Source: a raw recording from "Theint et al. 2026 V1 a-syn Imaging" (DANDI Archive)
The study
Lewy body dementias involve alpha-synuclein aggregates in cortical neurons and impaired visual perception. The authors inject primary visual cortex (V1) of Thy1-jRGECO1a mice with alpha-synuclein pre-formed fibrils, which seed aggregates, or a control solution, and image the awake mice through a cranial window over the following months.

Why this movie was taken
It is one of many recordings of spontaneous or visually evoked activity, not chosen for what it shows. Awake, head-fixed mouse, upper layers of V1, 7 months after injection; fibrils or control is not stated. Gratings drifting in one of 8 directions were shown to the opposite eye for 1 s, with 3 s of gray between; onset times and directions are not in the file. Two-photon imaging of jRGECO1a, which brightens when neurons and their processes fire; it does not report aggregates. Left: fluorescence. Right: dF/F of the same field, baseline each pixel's 30th percentile, black 0% to white +62%; faint flickering grain is photon noise. Excerpt of 59.6 s, 150 frames, each averaging 4 raw frames (10 Hz), so 0.4 s apart; 1.1 µm per pixel. Rigidly aligned; motion in depth and bleaching uncorrected.

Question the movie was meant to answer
Which neurons or processes in this field change their activity during grating presentation, when, and by how much?

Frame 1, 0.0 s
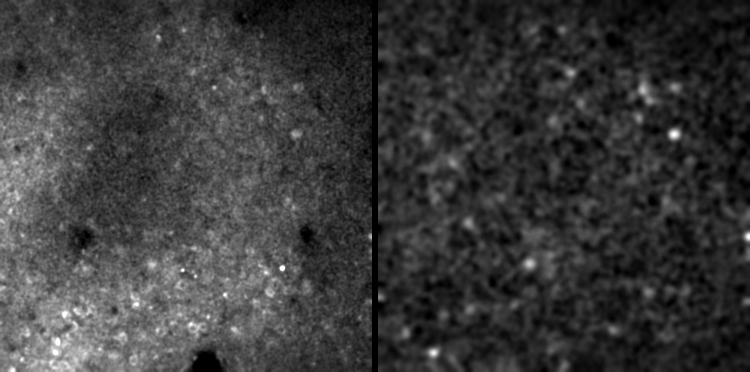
This is upper-layer mouse V1, where Thy1-driven jRGECO1a labels mainly excitatory pyramidal neurons. Many somata appear as small rings because the sensor fills the cytoplasm and is largely kept out of the nucleus; the haze between them is neuropil, the unresolved dendrites and axons of many cells. The dark gaps are probably blood vessels cut across or shadowing the tissue, and they contain no sensor. A few compact, very bright spots may be sensor accumulations, since jRGECO1a collects in lysosomes and there gives little calcium response [PMC4846379], so brightness alone does not mean firing.

When a pyramidal cell spikes, calcium enters through voltage-gated channels and jRGECO1a brightens quickly, then fades; its half-decay in V1 of Thy1-jRGECO1a mice is about 0.11-0.18 s [PMC6181368], so a brief burst can come and go within one or two 0.4 s frames. In healthy V1, each cell prefers certain grating directions and fires sparsely, so each 1 s grating should recruit a different subset; fibril-seeded aggregates might alter that recruitment.

At this moment a few scattered cells are active over a raised diffuse signal. The strongest signal in the upper right matches a visible soma, a second soma above it and another cell at the right edge are also lit, and the compact signal in the close-up overlies a faint cell body, so these cells probably fired just before or during this frame. Mean dF/F over the field is about 10%, which could be neuropil activity, though part of it may come from indicator that bleaches later. One frame cannot distinguish a grating response from spontaneous firing.

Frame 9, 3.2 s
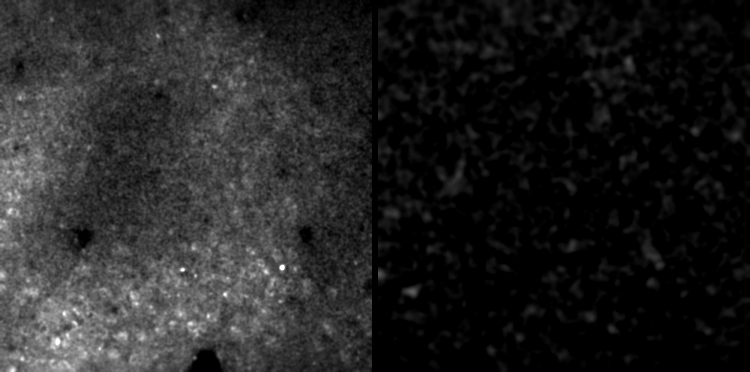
Different pyramidal cells fire briefly one after another, with no sustained shared response. The upper-right soma active at the start is back near baseline by 0.4 s, consistent with a short burst or a few spikes whose calcium is quickly pumped out and buffered. At 2.0 s a soma right of centre and another nearer the lower right brighten, with a few weaker cells elsewhere, and both have faded by 2.8 s. Most neighbours stay quiet, as expected of sparse firing, but without onset times these could be grating responses or spontaneous events.

Between 2.8 and 3.2 s the fluorescence of the whole field falls by about 7%. The cell bodies stay about as sharp as before, and the compact bright spots, which respond little to calcium, keep their brightness. A depth shift or a loss of light should have dimmed those spots too, so the drop is better explained by diffuse jRGECO1a signal falling in the neuropil, as many dendrites and axons become less active together. The sensor cannot say whether inhibition or loss of input caused it, and a very small movement is not excluded.

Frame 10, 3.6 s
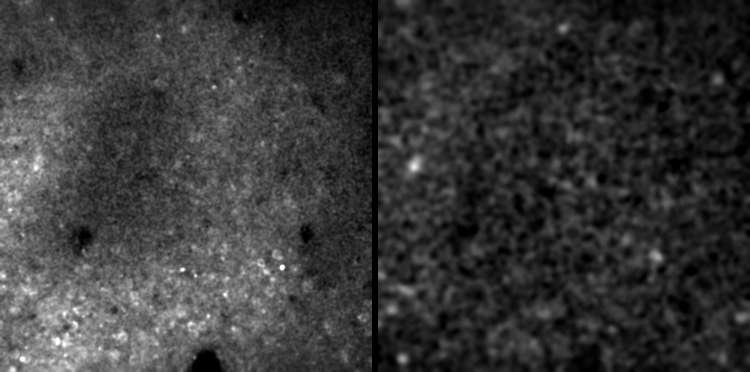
The diffuse signal returns in one frame, probably because many neuropil processes become active together. Fluorescence rises about 10% over the whole field between 3.2 and 3.6 s while the compact bright spots hold their brightness, which fits a calcium rise in unresolved dendrites and axons better than tissue moving back into focus. In other mouse V1 recordings, neuropil responds to drifting gratings more reliably than single somata and fluctuates coherently over at least 200 µm [PMC5519560], but one rise cannot show what drove this one.

Against this background, one cell in the bright neuropil beside the broad dim patch clearly stands out, reaching about 50% dF/F over a compact bright body in the fluorescence. It probably fired a few spikes, letting calcium into its soma, while most neighbours stayed near baseline. Weaker spots elsewhere, including one over a ring-shaped soma near the brightest compact spot, may be other active cells. Persistence followed by decay would favour firing.

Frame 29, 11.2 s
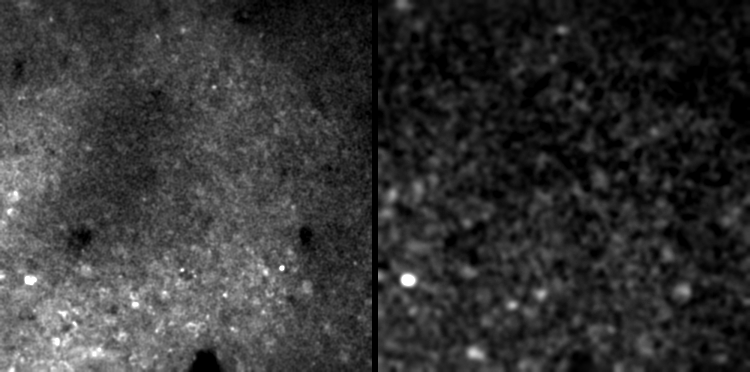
Activity passes from one small set of pyramidal cells to another, and one neuron near the left edge begins to stand out for longer. The cell singled out at 3.6 s is near baseline by 4.8 s, so its signal was brief. Diffuse signal peaks at 4.4 s and is about 10% lower by 5.2 s, with the compact spots unchanged, so neuropil activity probably rose and fell. A bottom-left soma reaches the display ceiling (at least 62%) at 6.4 s. The left-edge neuron lights up at 6.8 s and again, more strongly, from 8.0 to about 9.2 s; at 8.8 s a soma beside the brightest compact spot joins it.

At 10.0 s a soma beside the right-hand vessel gap and another in the left neuropil brighten strongly, and both have faded by 11.2 s. These local peaks probably include real firing. The accompanying field-wide rise is less trustworthy because the compact spots dim by about 10% at the same moment, suggesting a real, brief depth shift.

Now the left-edge neuron dominates, reaching the top of the scale while the surrounding neuropil stays low and the compact spots are back in focus, so a spike burst is the likeliest explanation. Several weaker somata join it, but without stimulus times a grating response cannot be separated from spontaneous firing.

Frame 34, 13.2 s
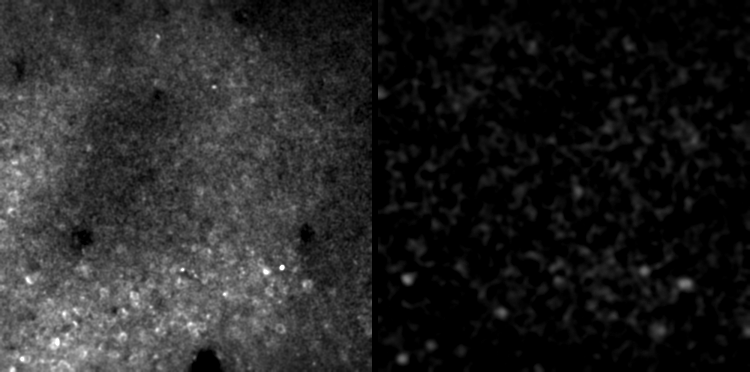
The left-edge neuron holds high calcium far longer than its neighbours, a change from the mostly brief signals of other cells. It stays at the top of the dF/F scale from 11.2 to 12.8 s and about halves by 13.2 s. Since jRGECO1a loses half its signal within about 0.2 s in these mice [PMC6181368], a plateau of 1.6 s means repeated spiking rather than one decaying burst.

Meanwhile an upper-right soma fires strongly at 11.6 s, remains bright at 12.0 s and is clearly weaker by 12.4 s, as expected of a short burst followed by calcium clearance. At 12.0 s a weaker, elongated signal below the left vessel gap may include a soma and proximal dendrite.

Now fluorescence has fallen about 8% across the field since 12.4 s, while the somatic rings and compact spots are at least as bright and sharp against it. Falling neuropil activity would do this by clearing the haze around the cell bodies, and it fits better than a depth shift. A ring-shaped soma below the right vessel gap stands out weakly and may be firing. Grating tuning remains unresolved without stimulus times.

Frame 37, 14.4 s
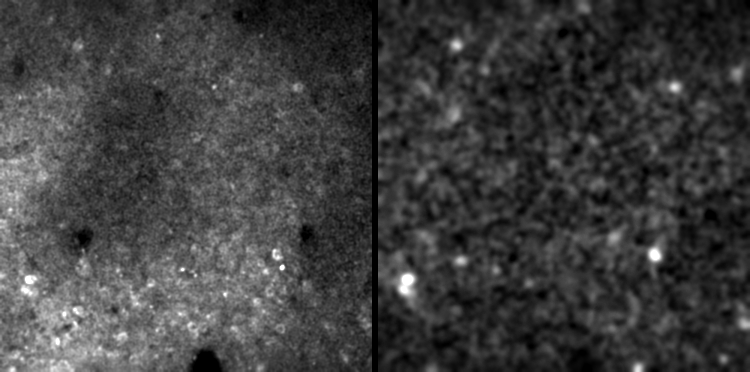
The left-edge neuron fires again, and a neighbour soon joins it. Its calcium signal strengthens at 13.6 s while the surrounding dF/F is still near zero, so the rise belongs to this cell. It tops the display scale at 14.0 and 14.4 s, as expected if further spikes add calcium faster than it is cleared. By 14.4 s a second soma touching it below is also at the ceiling. Shared input could recruit both, but one coincidence does not show it.

Elsewhere, an upper-right soma rises strongly at 14.0 s and is only slightly weaker at 14.4 s. The ring-shaped soma beside the brightest compact spot then lights up strongly, while a weaker upper-left cell builds. The weak soma below the right vessel gap has faded.

Diffuse fluorescence climbs about 14% between 13.6 and 14.4 s. The compact spots stay as bright as usual and the cell bodies stay sharp, so this is more likely a broad rise in neuropil activity alongside the somatic bursts than a depth shift. A grating could have recruited both, but the timing alone cannot show it.

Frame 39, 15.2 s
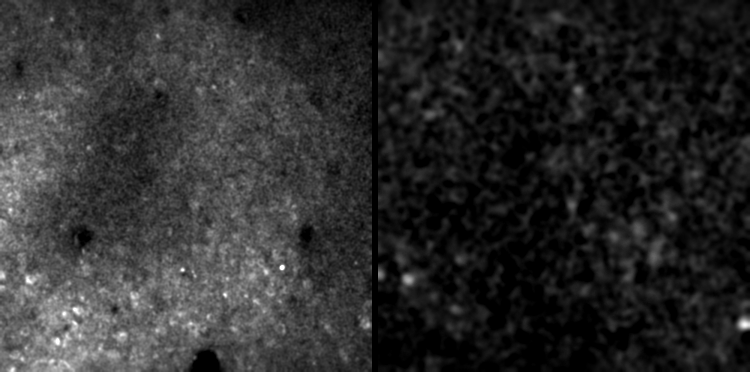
Most of the cells active at 14.4 s are losing their calcium signal while one right-edge neuron regains it, so activity is again passing between a few pyramidal cells. The right-edge neuron, moderate at 14.4 s and slightly weaker at 14.8 s, is the brightest cell at 15.2 s. It matches a bright body in the fluorescence and rises while its surroundings do not, so spiking is the likeliest cause.

The left-edge neuron drops below the display ceiling by 14.8 s but stays visible, whereas its lower neighbour nearly vanishes. Calcium extrusion and buffering contribute, with probably some continued firing in the first cell, because its signal outlasts the sensor's own decay. The upper-right soma is gone by 14.8 s. The ring-shaped soma beside the brightest compact spot stays lit then, but is lost by 15.2 s.

The diffuse signal falls about 7% from 14.4 to 14.8 s and then holds steady. Cell bodies and compact spots keep their sharpness and brightness, so the neuropil has probably quietened along with the somata. At 0.4 s per frame these losses only show that the signals ended within a frame or two; they do not show inhibition.

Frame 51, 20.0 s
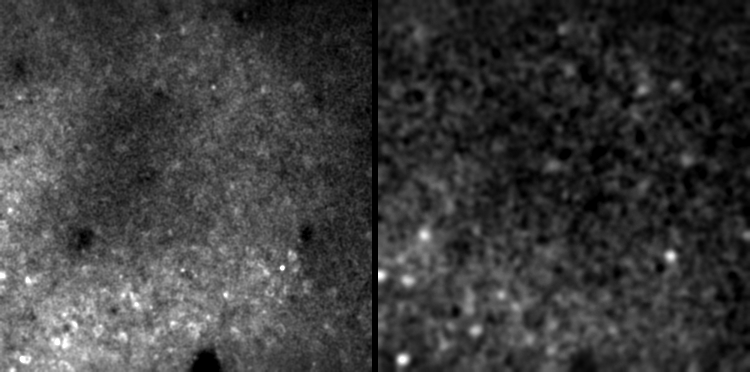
The left-edge neuron keeps returning. It fires again from 15.6 s, reaches the display ceiling at 16.0 s while dF/F around it stays low, remains clearly lit to 17.2 s, is near baseline by 17.6 s, and is moderately bright again now. Its strong spells at about 12, 16 and 20 s are spaced as a 4 s grating cycle would predict, although the one at 14 s is not. The right-edge neuron is dark by 16.0 s. A soma at the rim of the dim patch is faint at 16.0 s, peaks at 16.8 s and is gone by 17.6 s, another brief event.

From 17.2 to 18.4 s fluorescence falls about 12% over the whole field. The cell bodies stay sharp and the compact spots keep their brightness, so neither movement nor lost light explains it well, and a shared quieting of neuropil is likelier. Two left-neuropil cells visible at 17.6 s reappear at 19.2 s.

A bottom-left ring-shaped soma remains faintly visible through the drop and is bright at 19.2 and 20.0 s, probably from repeated spiking. A soma between the brightest compact spot and the right vessel gap strengthens between those times. Neuropil dF/F now rises broadly; the compact spots are about 5% dimmer than usual, so part of the rise may be refocusing.

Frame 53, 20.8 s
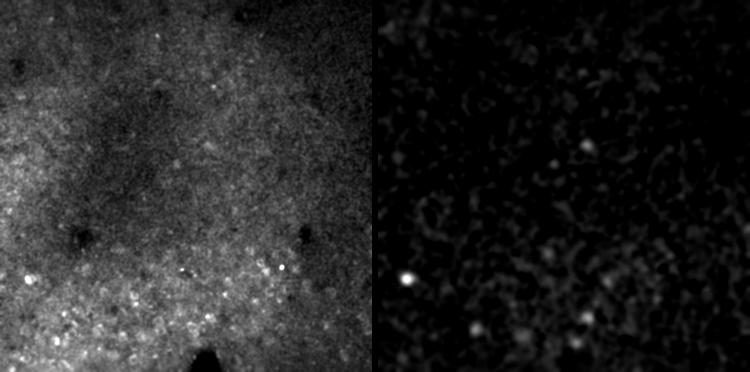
The left-edge neuron followed since 6.8 s keeps building calcium while most of its active neighbours lose their signal. It is moderate at 20.0 s, stronger at 20.4 s and the brightest cell at 20.8 s, even as dF/F around it collapses, so continued spiking is the likeliest cause. A soma in the lower-left neuropil also strengthens at 20.4 s, then weakens.

The bottom-left ring-shaped soma, the soma beside the right vessel gap and a cell higher in the left neuropil are all bright at 20.0 s but essentially lost by 20.4 s. Thy1-jRGECO1a halves in under 0.2 s [PMC6181368], so brief bursts that end together can vanish in one frame without any movement.

The field then loses about 9% of its fluorescence by 20.8 s while the compact spots stay bright, so the neuropil signal itself probably falls, which does not by itself show inhibition. Small signals emerge above the bottom vessel gap and near the centre, over visible bodies, and are probably new firing.

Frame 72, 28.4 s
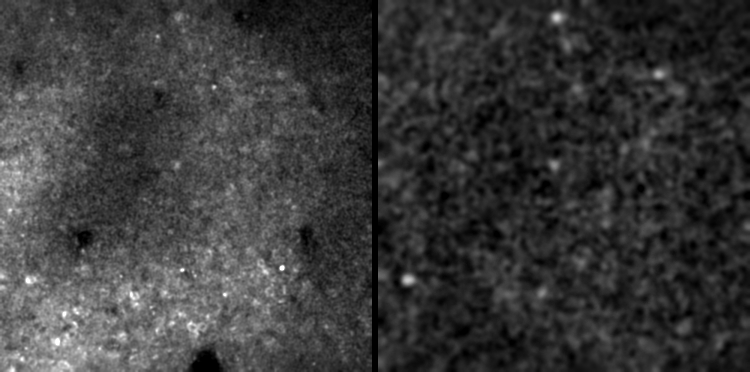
Pyramidal cells are recruited in changing small sets, and a beat close to 4 s, the stimulus cycle, is now visible. The left-edge neuron is back near baseline at 22.0 s. A bottom-left soma fires strongly at 22.4-22.8 s. At 23.2 s a wider group lights up: left-neuropil somata, a pair of cells just below the left-edge neuron, a soma at the top of the field and a clear one at the lower right. The left-edge neuron is not among them, so these neighbours can be active without it. It then fires at 24.0-24.4 s, with its touching neighbour also lit at 24.0 s, so the two partly overlap.

The diffuse signal falls about 11% from 24.4 to 25.2 s with the compact spots unchanged, so this near-silent spell is probably a real lull in neuropil and somata rather than lost focus. At 27.2 s two upper-right cells and one near the field's centre line brighten, then fade by 28.4 s. The left-edge neuron and the top soma are then active again.

The left-edge neuron has now had strong spells at about 8, 12, 16, 20, 24 and 28 s, and the neuropil has peaked at 4.4, 16.4, 20.0, 24.4 and 28.4 s. Such spacing makes gratings the likely drive for much of both, though firing at 14 s and diffuse peaks at 10.0, 14.4 and 22.8 s show other activity too. Direction tuning cannot be read.

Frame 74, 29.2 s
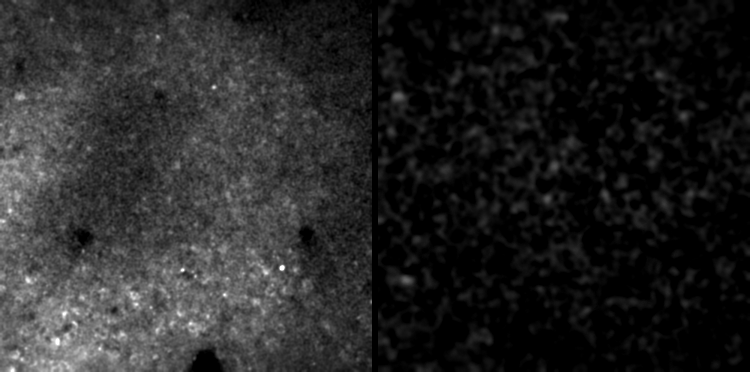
The active set of pyramidal cells loses its signal in two steps, while the neuropil falls only in the first. At 28.8 s the left-edge neuron, the top soma and an upper-right soma still stand out, while the diffuse signal around them has dropped 8% and a small signal above the bottom vessel gap is gone. The somatic rings and compact spots stay as sharp and bright as before, so a real fall in neuropil activity is the best explanation.

By 29.2 s the field is no dimmer and the cell bodies are, if anything, slightly crisper. The top and upper-right somata nearly vanish and the left-edge neuron is only faint. Calcium clearance after their bursts is enough to explain this, because the sensor halves in under 0.2 s [PMC6181368]; one frame cannot measure the decay, and nothing here shows inhibition. A weak upper-left soma emerges, perhaps a few spikes.

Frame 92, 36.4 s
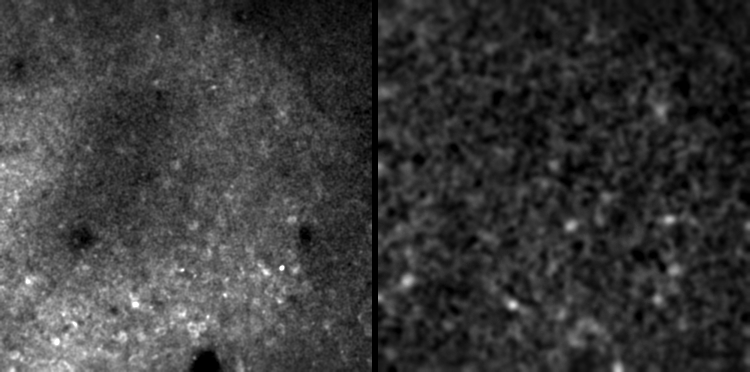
Firing passes through another series of separate pyramidal cells, two of them very strongly. At 29.6 s a soma beside the brightest compact spot reaches about 60% dF/F while almost the whole field is dark, and it is still lit at 30.0 s; a rise so confined is hard to explain except by spiking. At 31.6 s a scattered group lights up: two left-neuropil somata, one above the bottom vessel gap, one beside the brightest compact spot and one at the lower right. By 32.8 s they have largely faded and a cell on the right edge is bright. At 34.0 s a bottom-left soma reaches the top of the dF/F scale while the neuropil stays low and is still there at 34.4 s; it is dark by 35.2 s, when a ring-shaped upper-right soma dominates.

The left-edge neuron is only weakly lit from 32.0 to 32.8 s and recovers to about 45% now, again close to a multiple of 4 s. Other peaks near the centre, beside the right vessel gap and in the left neuropil overlie visible bodies and may include firing.

Diffuse fluorescence has jumped about 10% since 36.0 s. The compact spots dim and smear by several percent, so a depth shift contributes, but the jump also falls on the 4 s beat seen earlier, so a neuropil response probably does too.

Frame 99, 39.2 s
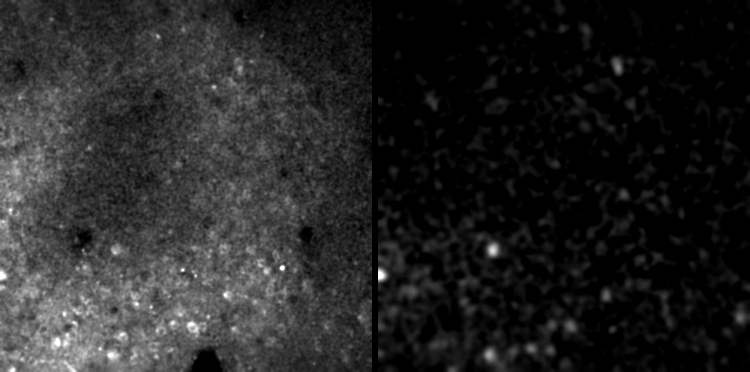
Firing moves on to a new set of pyramidal cells, and two of them gain or hold calcium as the signal around them collapses. The left-edge neuron stays lit at 36.8 s but is lost by 37.2 s, when the compact spots also dim by over 10%; a real depth shift is likely at that moment, so its decay cannot be timed. A cell higher in the left neuropil brightens at 37.6 s. A soma below and right of the field's centre is at the display ceiling at 38.0 and 38.4 s, in the fluorescence too, and is almost gone by 38.8 s, as expected of a brief burst. Two lower-field somata above the bottom vessel gap then fire strongly at 38.8 s.

A ring-shaped soma beside the left vessel gap strengthens from 38.8 to 39.2 s, while a cell cut by the left margin stays bright. Rising or persisting against a falling background makes spiking likely in both. An upper-right soma also remains visible from 38.4 s.

The diffuse signal falls about 5% at 39.2 s just as the compact spots are at their brightest, so quieter neuropil explains this drop better than lost light or lost focus.

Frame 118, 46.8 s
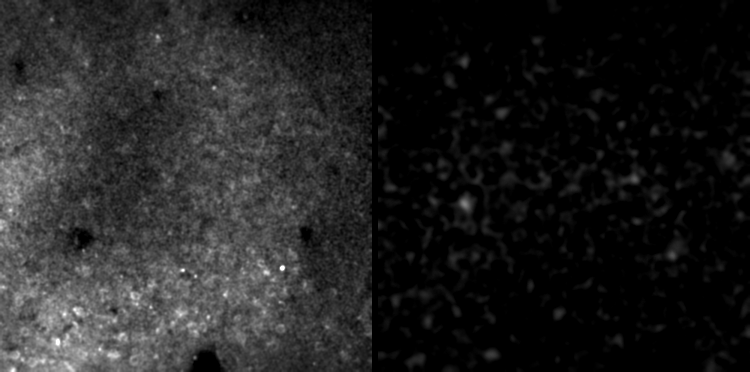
The pyramidal cells enter a sparser phase, with few cells active at once but some of them firing strongly. A soma beside the brightest compact spot is lit from 39.6 to 41.2 s, joined at 40.4 s by a neighbour, while the left-gap soma and the left-margin cell go dark. At 42.0 s a lower-left soma alone reaches the display ceiling for one frame over a clear body in the fluorescence, so a single burst is likely. At 45.2 s a cell below the right vessel gap and a right-edge cell are both at the ceiling, and at 46.4 s an upper-left soma reaches about 60% while almost everything else is dark.

Weaker signals fill the gaps: a small cell beside the right vessel gap at 43.2 s, the right-edge cell already at 44.4 s and still at 45.6 s, suggesting repeated spiking, and a broader patch at the left edge at 43.2 s that could be local neuropil.

The neuropil signal is low through much of this spell. Slow loss of baseline fluorescence, about 6% over the recording, and slightly dimmer compact spots at 43-44 s and now mean that bleaching and a small focus change may hide weak firing. The soft signal above the left vessel gap overlies no distinct soma.

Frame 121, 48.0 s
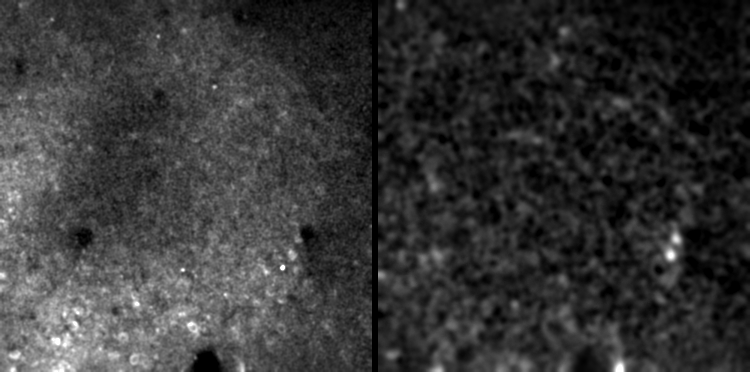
Firing becomes denser again, first at the lower left, then beside the right vessel gap. The bottom-left soma that fired at 34.0 s jumps to the top of the dF/F scale at 47.2 s while most of the field stays low, so a spike burst is likely. It stays bright at 47.6 s and has lost most of its signal now. Two adjacent lower-left somata strengthen from 47.2 to 47.6 s, then disappear from dF/F; their bodies remain visible, so falling calcium is a better explanation than loss of focus.

Meanwhile a small cell just below the right vessel gap, lit at about 30% since 47.2 s, brightens to the display ceiling and a close neighbour joins it. The first cell's earlier rise favours firing. Diffuse fluorescence rises about 7% at the same time; the compact spots are only slightly dimmer, and the rise falls on the 4 s beat seen earlier, so a grating-driven response of neuropil and these cells is likely, though not proven. The bright signal beside the bottom vessel gap lies on a vessel border at the field's edge, where tissue movement could produce it.

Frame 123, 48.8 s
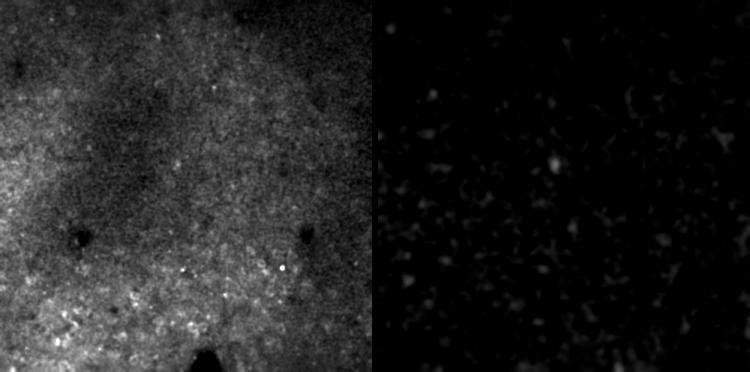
Activity passes from the pair beside the right vessel gap to a few cells nearer the field's centre, and then the neuropil goes quiet. By 48.4 s the pair has lost most of its signal while many lower-left rings remain visible, so a brief burst followed by calcium clearance fits.

At 48.4 s a small cell at the right rim of the dim patch lights up, together with a slightly brighter cell below it and a weaker one at the upper right. The rim cell overlies a body that also emerges in the fluorescence and is still the clearest signal at 48.8 s, so it probably fired. It also lit up at 4.0-4.4, 16.4-17.2 and 28.4 s, each time close to the 4 s beat, which makes it a likely grating-responsive neuron.

Between 48.4 and 48.8 s fluorescence falls about 9% almost everywhere. The somatic rings become slightly clearer rather than smeared, and the compact spots do not dim, so this is probably a fall in neuropil activity rather than movement. It is not evidence of inhibition.

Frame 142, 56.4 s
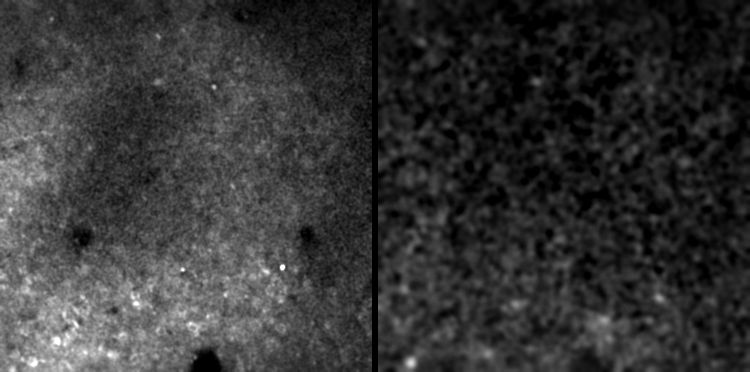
The pyramidal cells go from a quiet spell, with one cell active at a time, to a scattered group firing together. Diffuse dF/F is essentially zero at 49.2 s. At 51.2 s a soma beside the brightest compact spot is the only clear signal, moderate in dF/F and visible in the fluorescence, so a few spikes are likely; at 52.0 s an upper-right soma takes over, and almost no cell is lit at 54.0 s. Cell bodies stay sharp at these low points, so quiet neuropil is the main explanation, with slow bleaching adding to the low late dF/F.

At 54.4 s a left-neuropil soma reaches about 60%. At 55.2 s separate cells light up at the upper right, right of the dim patch, in the left neuropil and at the bottom left. Several match bright bodies, so a grating could have recruited them, but spontaneous co-firing fits equally well because they fire before, not on, the 4 s beat.

Now those cells are lost and a neighbouring bottom-left soma is the clearest signal. Diffuse fluorescence has risen about 6% on the beat, but the compact spots dim by about 8% as many rings blur, so movement probably contributes to that rise and to the broad patch beside the bottom vessel gap.

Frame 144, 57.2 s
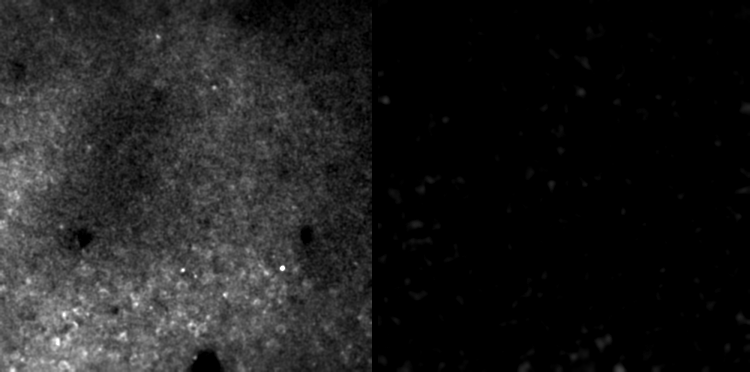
Two lower-field cells hold or gain calcium briefly while the bottom-left soma loses its signal, and then nearly all signals disappear. By 56.8 s the bottom-left soma is lost in dF/F. A small soma in the lower-left neuropil, already faintly lit at 56.4 s, stands out more clearly over a bright body even as dF/F falls around it, so a few spikes are likely. The broad patch beside the bottom vessel gap also contracts to a compact peak that brightens to nearly 50% against the falling background. This makes a firing cell there more plausible than my last note suggested, although motion at the vessel border could still contribute.

By 57.2 s fluorescence has fallen a further 9% and dF/F is near zero almost everywhere, leaving only a weak trace beside that vessel. The compact spots, dim at 56.4 and 56.8 s, are back at their usual brightness, so the tissue has probably returned to its usual plane. The drop therefore mixes the end of a brief depth shift with quieter neuropil; it does not show inhibition, and neither cell's decay can be timed.

